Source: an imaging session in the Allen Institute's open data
# A motor cortex ensemble fades for four minutes, and the water keeps coming

One neuron in the motor cortex of a thirsty mouse was given control of a water spout: the more active the neuron, the faster the spout approached. For most of nine minutes the cell burst just before each drink, with one neighbour firing ahead of it and another behind. Then, within a trial or two, all three faded. For four minutes the first neighbour was almost silent and the other two cells gave less than half their usual response, while the mouse went on licking and drinking. Then all three returned to strength on the same trial.

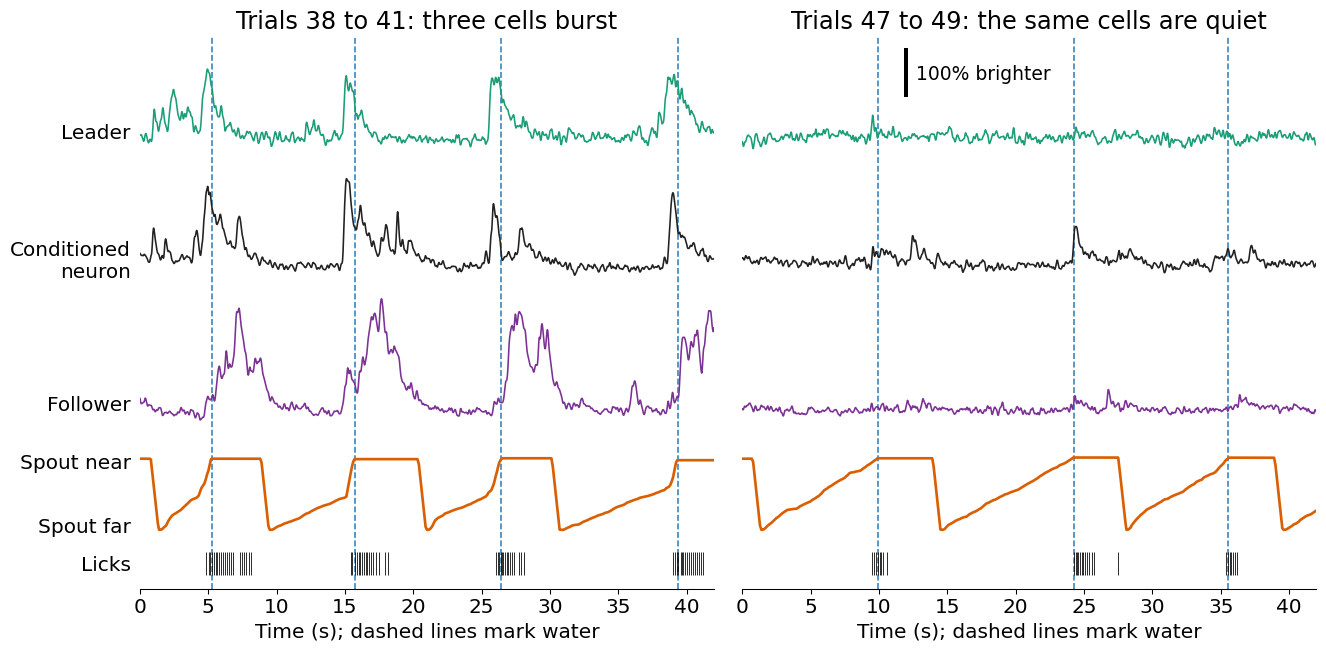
The figure shows the same three cells about two minutes apart, under the same task rule. On the left, a burst in the controlling neuron pulls the spout through the last part of its travel. On the right, at the deepest point of the lapse, the spout creeps in on little more than the cell's resting fluorescence. This patch of cortex showed at least two patterns of activity around the same drink, and the task let both earn water.

## The circuit and the task

Layer 2/3 of motor cortex is a recurrent network that combines sensory and long-range input and passes its activity to the deeper neurons that command movement. A brain–computer interface probes this network by making reward depend on a single cell, the conditioned neuron. In a published version of the task, conditioned neurons increased their activity within tens of trials, and more than the cells around them (Daie and colleagues, 2026, a bioRxiv preprint).

Here, two-photon imaging followed 36 hand-picked cells 150 µm deep in the primary motor cortex of a nine-month-old female mouse, at 58 frames per second. The mouse carried the gene for the calcium indicator XCaMP-G. The records give neither the cell class that expressed it nor the training day. Activity is given below as the percentage by which a cell brightened above its resting level. A burst of the conditioned neuron means a peak above 70%.

After 104 seconds of imaging with no task came 127 trials in 27 minutes. On each, the spout withdrew 7 mm, a tone sounded, and the neuron had 10 seconds to bring the spout back. A lick within 2 seconds of arrival released water. After a success, the next trial waited until the neuron was quiet. The experimenter made the task harder in five steps, until the same travel needed about four times as much signal. The spout arrived on 116 trials and the mouse drank on 100. On 79 of those it was already licking during the last 2 mm or so of the approach. Only licks that touched the spout were registered.

The signal sent to the spout closely tracked the conditioned neuron, which ties imaging to behaviour within a few hundredths of a second. That cell's fluorescence alone predicts whether the spout arrived on 126 of the 127 trials.

## The conditioned neuron is one step in a sequence around licking

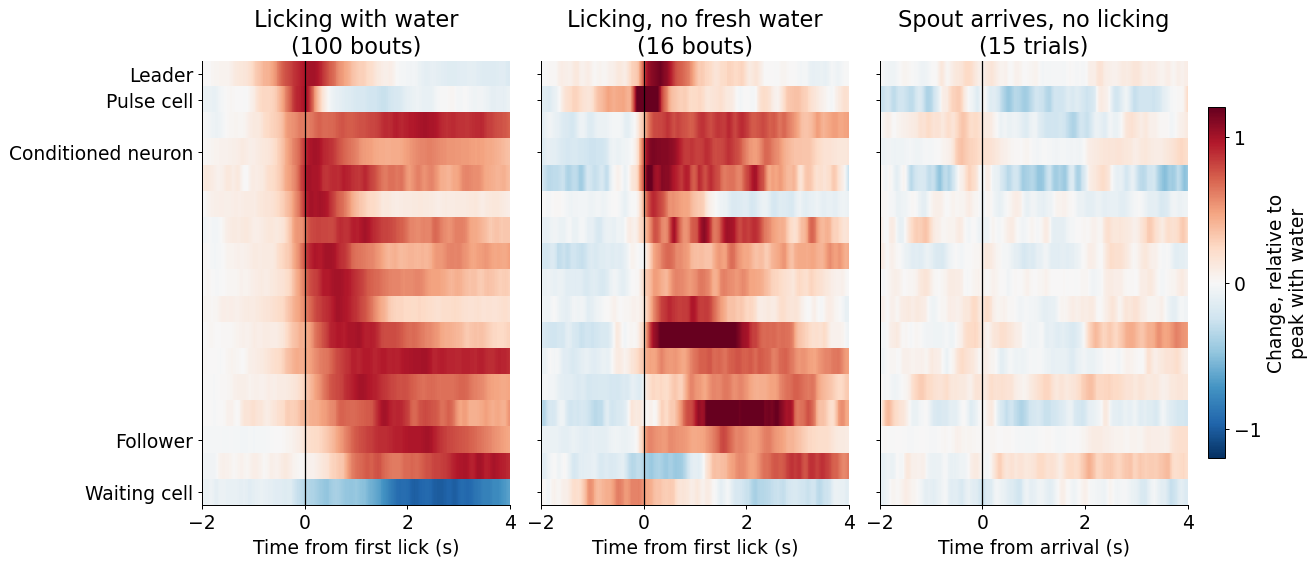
Sixteen of the 36 cells brightened by more than 20% around the start of a rewarded licking bout, far more than at randomly shifted times. Each is one row in the figure. They came on in order, reaching half their peak between 0.6 seconds before the first lick and 0.8 seconds after it. The last peaked 3.4 seconds after the first lick. The order was almost identical on odd and even trials (rank correlation 0.95).

The earliest cell, which I call the leader, was half-way up at 0.62 seconds before the first lick. The conditioned neuron came fourth, at 0.33 seconds before, and peaked at 89%. Its head start is partly built into the task, because its burst brings the spout within reach of the tongue. The strongest responder, the follower, was half-way up 0.67 seconds after the lick and peaked at 128% as the bout ended. The order held on single trials too. When both fired, the leader preceded the conditioned neuron on 33 of 40 trials, and the conditioned neuron preceded the follower on 45 of 48.

One further cell did the opposite. This waiting cell stayed bright while the spout approached and dimmed on 94 of 100 rewarded bouts, by a median of 18%. It behaves like a steadily firing neuron that is inhibited during drinking. No cell showed a reliable rise after the tone.

The delays between these cells are hundreds of milliseconds, far too long for single synapses. They more probably reflect successive phases of an action, such as getting ready, making contact and finishing the drink, stretched by the slow build-up of calcium.

## The cells follow the action, with or without water

The mouse supplied two natural controls. Sixteen times it licked the parked spout between trials, at least five seconds after the last drop. The sixteen cells then brightened by 23% on average, against 26% with water, a difference within trial-to-trial scatter. They peaked in much the same order (rank correlation 0.92).

On 15 other trials the spout arrived and the mouse ignored it. The same cells rose by 1%. Most of those trials came late, but the cells had not simply run down, because late trials with licking still drove them by 21%. So fresh water was not needed to recruit these cells, and the spout's arrival was not enough.

The staggered start, however, largely vanished when the spout was already within reach. Thirteen of the sixteen cells then rose within 0.2 seconds of the first lick, and leader, conditioned neuron and follower within 0.1 seconds. They are therefore not a rigid chain in which each must wait for the one before. The early activity on ordinary trials may be preparation for the approaching spout, or it may accompany first licks that fall short and touch nothing.

## Part of the sequence drops out for minutes

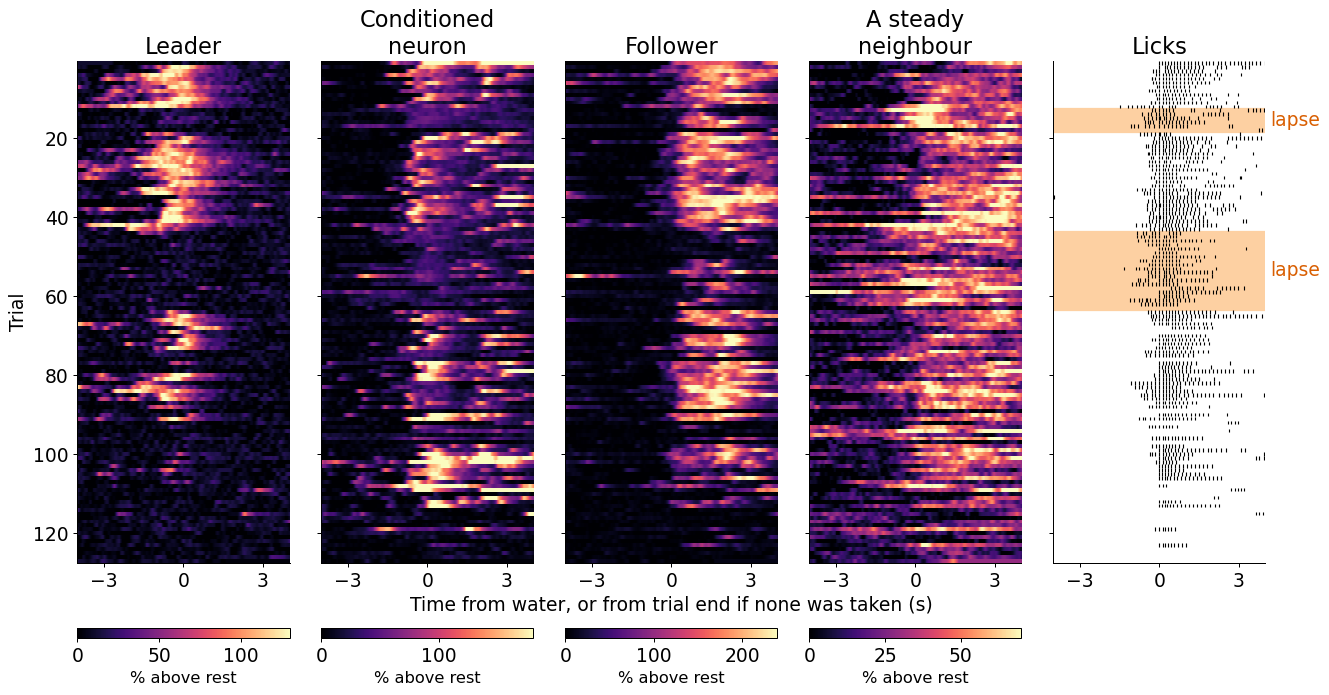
The leader was close to all-or-none. In the second before water, its activity fell into two groups, centred on 14% and 96%, with few trials between. Through the first 63 trials it changed between these states only 8 times, where a random order would give about 30. It lapsed on trials 13 to 18, for about a minute, and again on trials 44 to 63, for four minutes.

The long lapse took other cells with it. Comparing the 23 rewarded trials before it, the 18 within it and the 24 after it, the leader's activity before water went from 96% to 11% and back to 61%. The conditioned neuron went from 74% to 30% to 59%. The follower's activity after water went from 147% to 48% to 159%, and a fourth cell's from 62% to 20% to 48%. I will call these four the ensemble. Only the leader stayed off throughout. The follower began to recover within two minutes, and briefly doubled its brightness after 11 of the 18 drinks.

The rest of the circuit stayed active. The steady neighbour in the figure gave 44%, 41% and 43% after water in the three periods, and two cells responded about 50% more strongly during the lapse than before it. The change was nonetheless written widely enough to be read without the leader or the conditioned neuron. The other 34 cells revealed whether the leader had fired on 85% of held-out trials, against 51% when the trial labels were shifted. Dim cells alone gave 73%, so part of that signal may be tissue movement or background light.

The mouse was still attending to the task. On 15 of the 18 rewarded lapse trials it began licking before the spout arrived, and its tongue kept the same rhythm, 7.2 licks per second, in all three periods. Its bouts were shorter, about 13 licks against 16 before and 15 after, and ended 1.1 seconds after the water instead of 1.9. Yet the follower was weaker even in bouts with similar numbers of licks. Nor had the cells drifted out of focus: their resting brightness changed by less than 4% as the lapse began.

My best guess is that the ensemble belongs to an optional movement that usually accompanies licking, such as a shift of the forelimbs or trunk, and that the mouse made less of it for a while. That would explain how cells can follow licking so closely and yet fade while it continues. The brain itself shifted about 1 µm less during licking when the leader was off, which fits. No body movements were measured here, so an internal switch remains possible. Other work shows that mice hold discrete performance states for about 15 to 40 trials, and that arousal and uninstructed movements predict those states (Hulsey and colleagues, 2024, Cell Reports).

The ensemble was not one permanent unit. On trials 64 to 91 the leader came and went with no clear runs, and the follower fired fully without it. After that the leader fired before only 1 of 16 rewards, yet the conditioned neuron gave seven of its ten largest bursts in this last stretch. Inputs that can recruit these cells separately fit better than the leader driving the others.

## Bursts paid, but water came without them

The neuron that controlled reward could afford to fade because the spout never really stopped. The fluorescence threshold for moving it lay about 17% below the cell's median brightness before the task. The published protocol places that threshold at the median. Here the cell was above it 95% of the time, and resting fluorescence alone supplied about half of the spout's travel on a typical trial. Smaller rises, some probably from surrounding tissue, could supply the rest. Forty of the 116 arrivals involved no burst, including 16 of the 18 in the long lapse.

The lapse therefore cost little. The mouse earned 4.5 rewards per minute within it and 4.4 on the other trials of the same difficulty. The spout was somewhat slower in the lapse, 7.5 seconds against 6.4, but the quieter cell let the next trial start sooner, after a wait of 0.5 seconds against 1.3.

That comparison understates what a burst was worth, because the trials outside the lapse also included burstless approaches and ignored arrivals. At the same difficulty, the spout arrived in a median of 5.5 seconds with a burst and 7.6 seconds without. Leaving ignored arrivals aside, trials with a burst yielded 5.4 rewards per minute and trials without yielded 4.0. Over the whole session, all 76 approaches with a burst succeeded, and all 11 time-outs lacked one.

So more activity did bring a better result, as learning from reward requires, but a quiet cell still earned water on most trials. That may have left little pressure to hold the circuit in its active pattern. Both lapses ended straight after a trial without water, as if failure had jolted the circuit back. That is only an anecdote, and another failure within the long lapse had no such effect.

## The conditioned neuron kept its old habits

The conditioned neuron showed no clear learning, although rising difficulty and fading interest could hide some. Its activity in the last second of the approach was 63% on the first ten trials and 74% on trials 31 to 40. That rise was not reliable, and over the first 91 trials there was no upward trend. The cell burst 9.3 times per minute before the task and 9.9 times per minute during it.

Its bursts were tied to licking. Three quarters came within a second of a lick, against a third expected by chance. A burst during the approach typically began with the spout half-way in and finished the journey within a second, and the cell then often peaked again as the mouse drank. Counting each run of peaks once, about half began during the approach, which also made up half the session. The cell thus showed no overall preference for the time when it could move the spout.

Its partners were in place before the first trial. With no task running, a handful of shared bursts, perhaps spontaneous movements, already gave it a correlation of 0.60 with the leader and 0.71 with the follower, against 0.31 for a typical neighbour. The cells it was most coupled to then were largely the ones it was most coupled to in the task (correlation 0.76 across the other 35). The likely reading is that the interface tapped an existing movement-related group, shaped by ordinary behaviour or earlier training days. On this reading, the nearing spout prompted the action, and the accompanying burst drew the spout the rest of the way. Because the burst itself moves the spout, these data cannot show whether distance or elapsed time was the trigger.

## One cell pulses more and more without licking

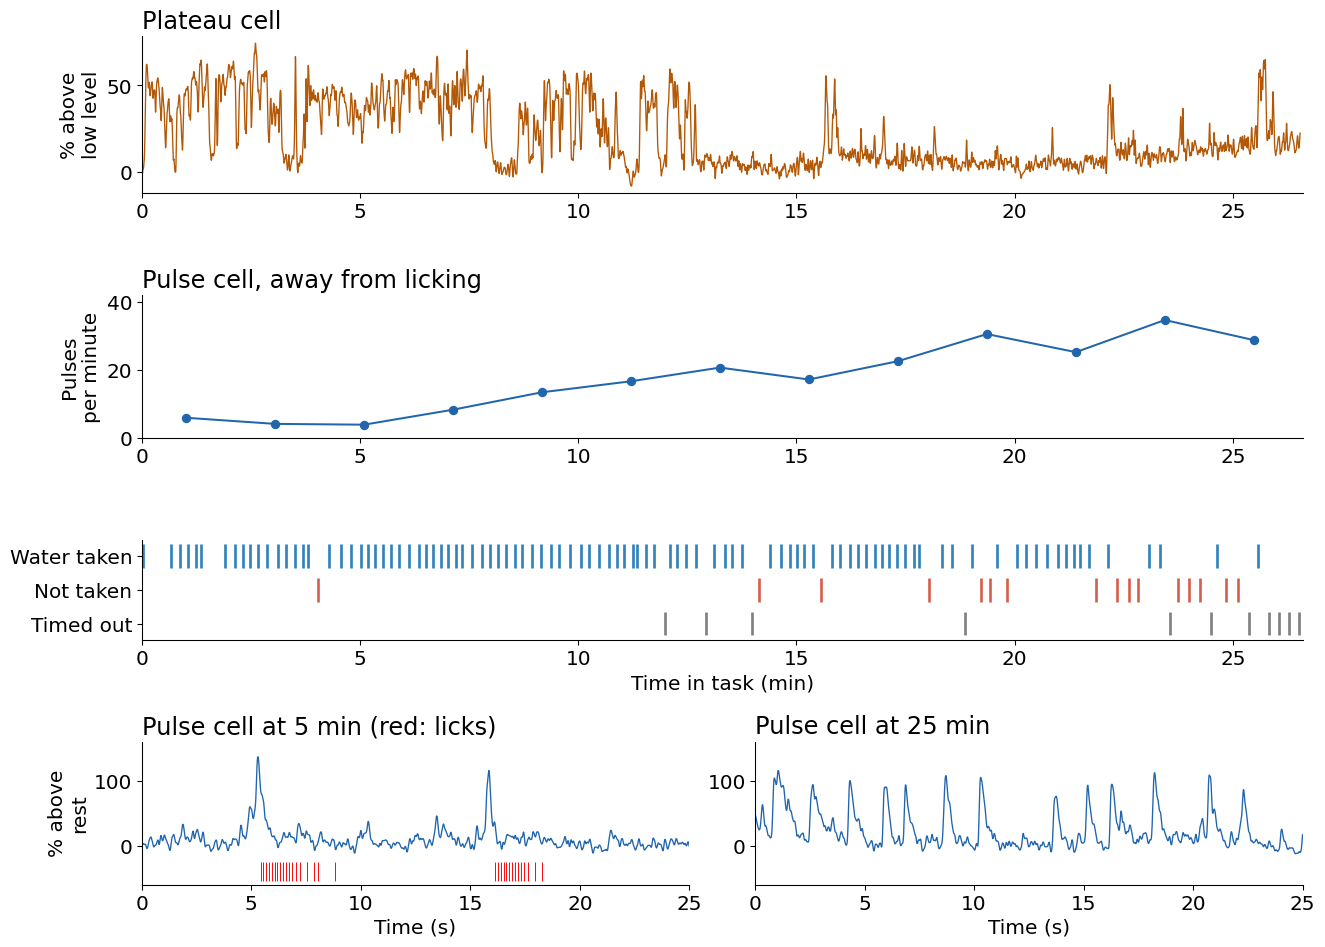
The most distinctive neighbour fired brief, similar-sized pulses, about 0.3 seconds wide, that roughly doubled its brightness. This pulse cell marked the start of licking and then usually fell silent as the bout continued. A pulse came between 0.8 seconds before and 0.2 seconds after the first lick in 77 of 100 rewarded bouts and in all 16 bouts without fresh water. Chance would give 27%.

Over the session it began to pulse more and more on its own. Away from licking, its rate climbed sixfold, from 5 per minute in the first 30 trials to 30 per minute in the last 36. The rate before the task, 14 per minute, lay in between. Late in the session the median gap between pulses was 1.7 seconds. Pulse size hardly changed (97% early, 105% late), and no other cell exceeded 9 such events per minute, so better visibility is an unlikely cause.

The cell still announced most licking bouts, but a pulse no longer meant much. Early on, about half its pulses marked the start of a bout, and at the end only 9% did, partly because bouts had become rarer. One guess is that it signals a small mouth or face movement that opens each bout, which a thirsty mouse holds back and a sated one makes freely. Another is that inhibition onto the cell weakens as engagement fades.

## A plateau cell switches off minutes before interest fades

Another neighbour, at the top of the same figure, moved between two sustained levels. Its high level was about 41% above its low one and could last a minute or more, spanning several trials. This plateau cell was high for 3% of the time before the task and 74% of the first 12.7 minutes of the task. It then dropped, and was high for only 4% of the remainder. The image sat in nearly the same place at both levels, and no other cell followed it closely.

Before the drop the mouse drank on 60 of 61 arrivals, and for six minutes afterwards it still drank on 24 of 27. Only over the last 36 trials did this fall to 16 of 28. The licking sequence weakened over the session too, from 33% in the first 25 rewarded bouts to 24% in the last 25, while the bouts themselves shortened. The conditioned neuron's own response to licking held steady, at 66% and 68%.

The plateau cell was often high both before and during the long lapse, so it does not simply report the ensemble's state. Its drop did come at the last drink of that lapse, 25 seconds before the ensemble returned, which may be coincidence. Its sustained brightness probably reflects steady firing kept up by a slow input, related perhaps to arousal or a held posture. A single switch in a single cell cannot separate those from the mere passage of time.

## How far this goes

These are hand-picked cells in one mouse on one day, so the fractions do not describe motor cortex as a whole. The lapses were noticed in the data and not predicted. The signals include light from surrounding processes, and the brain shifted by about 4 µm during licking. Many dim cells showed small, brief changes that could be this motion, so I set aside responses under 20% and one larger signal that was mostly motion. Removing the fluctuations shared by the dim cells left the ensemble's drop during the lapse essentially unchanged.

What the session does show is that steady success can hide large changes in cortex. While rewards came at a nearly constant rate, some of the strongest lick-related cells faded from the sequence and rejoined it, and one of them was the very neuron on which the reward was meant to depend.

